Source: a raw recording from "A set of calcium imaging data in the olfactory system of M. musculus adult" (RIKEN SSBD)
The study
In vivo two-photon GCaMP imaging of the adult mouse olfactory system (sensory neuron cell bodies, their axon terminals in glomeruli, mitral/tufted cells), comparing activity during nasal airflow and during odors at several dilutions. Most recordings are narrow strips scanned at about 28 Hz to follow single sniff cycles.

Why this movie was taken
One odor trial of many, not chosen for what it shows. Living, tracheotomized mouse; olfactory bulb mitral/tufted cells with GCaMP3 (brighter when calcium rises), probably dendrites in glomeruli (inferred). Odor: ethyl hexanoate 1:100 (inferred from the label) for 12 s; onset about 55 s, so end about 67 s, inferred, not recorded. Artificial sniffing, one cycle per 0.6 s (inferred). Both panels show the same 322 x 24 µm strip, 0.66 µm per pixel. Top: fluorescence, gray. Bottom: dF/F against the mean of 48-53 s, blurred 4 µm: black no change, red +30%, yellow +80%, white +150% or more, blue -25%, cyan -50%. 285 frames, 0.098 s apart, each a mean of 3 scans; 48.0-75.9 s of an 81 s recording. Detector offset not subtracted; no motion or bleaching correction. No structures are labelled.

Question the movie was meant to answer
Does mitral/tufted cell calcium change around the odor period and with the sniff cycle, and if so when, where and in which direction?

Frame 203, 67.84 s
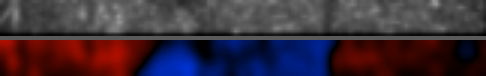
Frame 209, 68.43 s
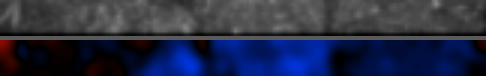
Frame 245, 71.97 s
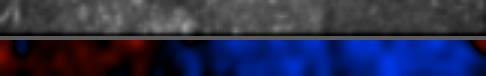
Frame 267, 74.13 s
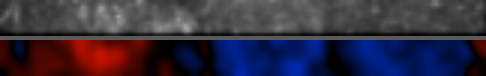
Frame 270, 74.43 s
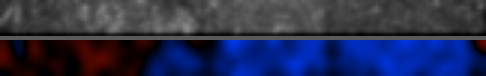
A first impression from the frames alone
After odor, resting calcium and the airflow beat both fall in the strongly driven territories. Seen: central and far-border tufts stay about 10-15% below their pre-odor mean for most of the last 7 s, and their 0.6 s beat falls to less than half its pre-odor size. The weakly driven bordering tufts keep a nearly normal beat and climb back toward their mean. Inference: the after-effect scales with the preceding odor drive, so it may be a glomerulus-specific loss of airflow sensitivity, through adapted sensory neurons or lasting presynaptic or periglomerular inhibition. If it holds, airflow coding depends on recent odor history.

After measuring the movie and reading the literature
Airflow beat shrinks after a strong odor
In four of four trials of one field of view, two strongly odor-driven regions of a mouse olfactory bulb stayed below their earlier calcium level after a 12-second odor and, in most comparisons, answered each artificial sniff more weakly than a weakly driven neighbor did; the cause is untested.

What is missing comes first. No blank, weaker dilution, sensory-terminal movie or flow trace was available, so cause and site are untested. Strict scaling with odor drive was testable and came out against the claim.

Mitral and tufted dendrites in three territories beat with the artificial sniff before odor, probably because airflow excites sensory neurons (established knowledge). After a strong 12 s odor, the central territory and the tufts beyond the sharp border stay below their earlier level, about 11 and 12% in the main movie on the color scale, and their beat falls to 0.38 and 0.49 of its size. The weakly driven border tufts keep 0.70, less than "nearly normal".

Across four trials of this one field, both strongly driven territories lose more mean fluorescence than the weak one (4 of 4 each). The far-side beat falls more than the weak territory's in 4 of 4, the central beat in 3 of 4; trial 2 shows no difference.

Data handling is an unlikely but not excluded source. Averaging three scans, blurring and display gamma act equally before and after odor, and free-frequency and per-cycle measures agree. My registration recovers only half of injected shifts, and fine contrast falls 9-23%, so small focus changes remain possible. Trial 1 was already declining. The excerpt starts at 48 s and stops at 75.9 s, hiding earlier history and full recovery. Far-side brightness relative to the dark gap returns by the next trial, which bleaching would not give if files are in time order.

Losing part of the beat should itself lower the mean, but with decay measured at odor offset this falls short in the central territory in 3 of 4 trials. A separate resting fall is possible, not shown.

Scaling fails in several places: the far side falls most in trial 1, where it responded least; the far-left tufts in the main movie respond more than the border tufts yet end above baseline; the center is better spared when it responds more. The weak territory also loses 22-35%, so a shared airflow or adaptation change is possible.

Temporary sensory-neuron adaptation is the simplest account, about 55%, by inference. PMC4585128 found reduced mitral/tufted odor responses after 30 s of odor and placed the cause in sensory neurons, but uniformly across strengths. What remains as new is the unequal loss of the clean-air beat in the first seconds after odor. The probable source paper could not be opened, so it may already plot this. The finding is reproducible in one field and probably a new case of known adaptation.

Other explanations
1. Lasting presynaptic or periglomerular inhibition, or terminal depression (about 20%). For: territory-bound, lasts seconds. Against: nothing specific; not separable from peripheral adaptation here.

2. GCaMP3 nonlinearity (about 10% as main cause; likely contributor). For: beat and mean fall together; local-brightness ratios rise to C 0.44-0.74, R 0.52-0.65, L3 0.69-0.83. Against: needs a prior calcium fall. The gray black level makes this correction too strong.

3. Weaker nasal flow after valve switching (about 7% alone; plausible for the shared part). For: weakly driven L3 also loses 22-35% in 4 of 4. Against: would need territory-specific flow thresholds to explain R. No flow trace or blank.

4. Movement, focus or bleaching (about 5%). For: contrast falls 9-23%, registration under-corrects by half, vertical drift estimates reach 2.25 px in trial 1, 1.3 px in trial 2 and 1.7 px in trial 3, and trial 1 drifts down before odor. Against: pattern correlation 0.84-0.97; different behavior across borders; R relative to the dark gap returns from 0.96, 1.09, 1.05 at the end of trials 1-3 to 1.25, 1.30, 1.34 at the start of the next, from a check levels, a ratio independent of display scaling. This assumes file order is time order.

5. Blood-vessel dilation (about 3%). Could lower the mean; would not lower the beat relative to local brightness.

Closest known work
Nearest opened: PMC4585128 (passages). Mitral/tufted GCaMP2 glomeruli respond about 30% less to odor 1 min after a 30 s exposure, recovering by 6 min, attributed to sensory-neuron adaptation. Same: output of glomeruli depressed after odor. Differs: tests odor, not clean-air sniffing, at minutes; finds the reduction uniform across response strength, which speaks against drive scaling. Left as new: the smaller clean-air beat in the first 8 s after odor, unequal between neighboring territories.
PMC8474650 (passages): adaptation to repeated 3 s odors with a bulbar contribution; no post-odor airflow beat in what I read.
PMC8059884 (passages): suppressed output often accompanies glutamate below baseline, sensory adaptation offered as one cause; measured to 0.5 s after odor.
PMC13116878 (passages): resting glomerular calcium partly airflow-driven; minutes, awake, no beat.
PMC7198493 (passages): odor and mechanical stimuli silence OMP-lacking sensory neurons; wild-type cells recovered swiftly after a mechanical stimulus, which does not favor lasting mechanical adaptation itself.
PMC7378796 (passages): sniff-locking; no post-odor loss in what I read.
PMC5719977, PMC8275716, PMC12506969: opened, my search words found nothing relevant.
PMC4299258: not available; by its title in a reference list, odorant receptors underlie mechanosensitivity.

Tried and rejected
Far-left tufts as a spared-beat control: pre-odor beat near noise. Registration as proof against motion: withdrawn, it recovers about half of injected shifts. Beat loss as full account of the mean fall: withdrawn, short in C in 3 of 4 trials. Strict drive scaling: contradicted. Decline already under way before odor: second-half over first-half pre-odor beat is 0.81-1.26 in trials 2-4, but 0.67-0.75 in trial 1, so trial 1 is confounded. Phase slip, jitter or gamma as causes: free frequency, per-cycle amplitude and gamma leave ratios within about 0.06. Full recovery: not measurable in the excerpt. First script failed on syntax; last searches refused.

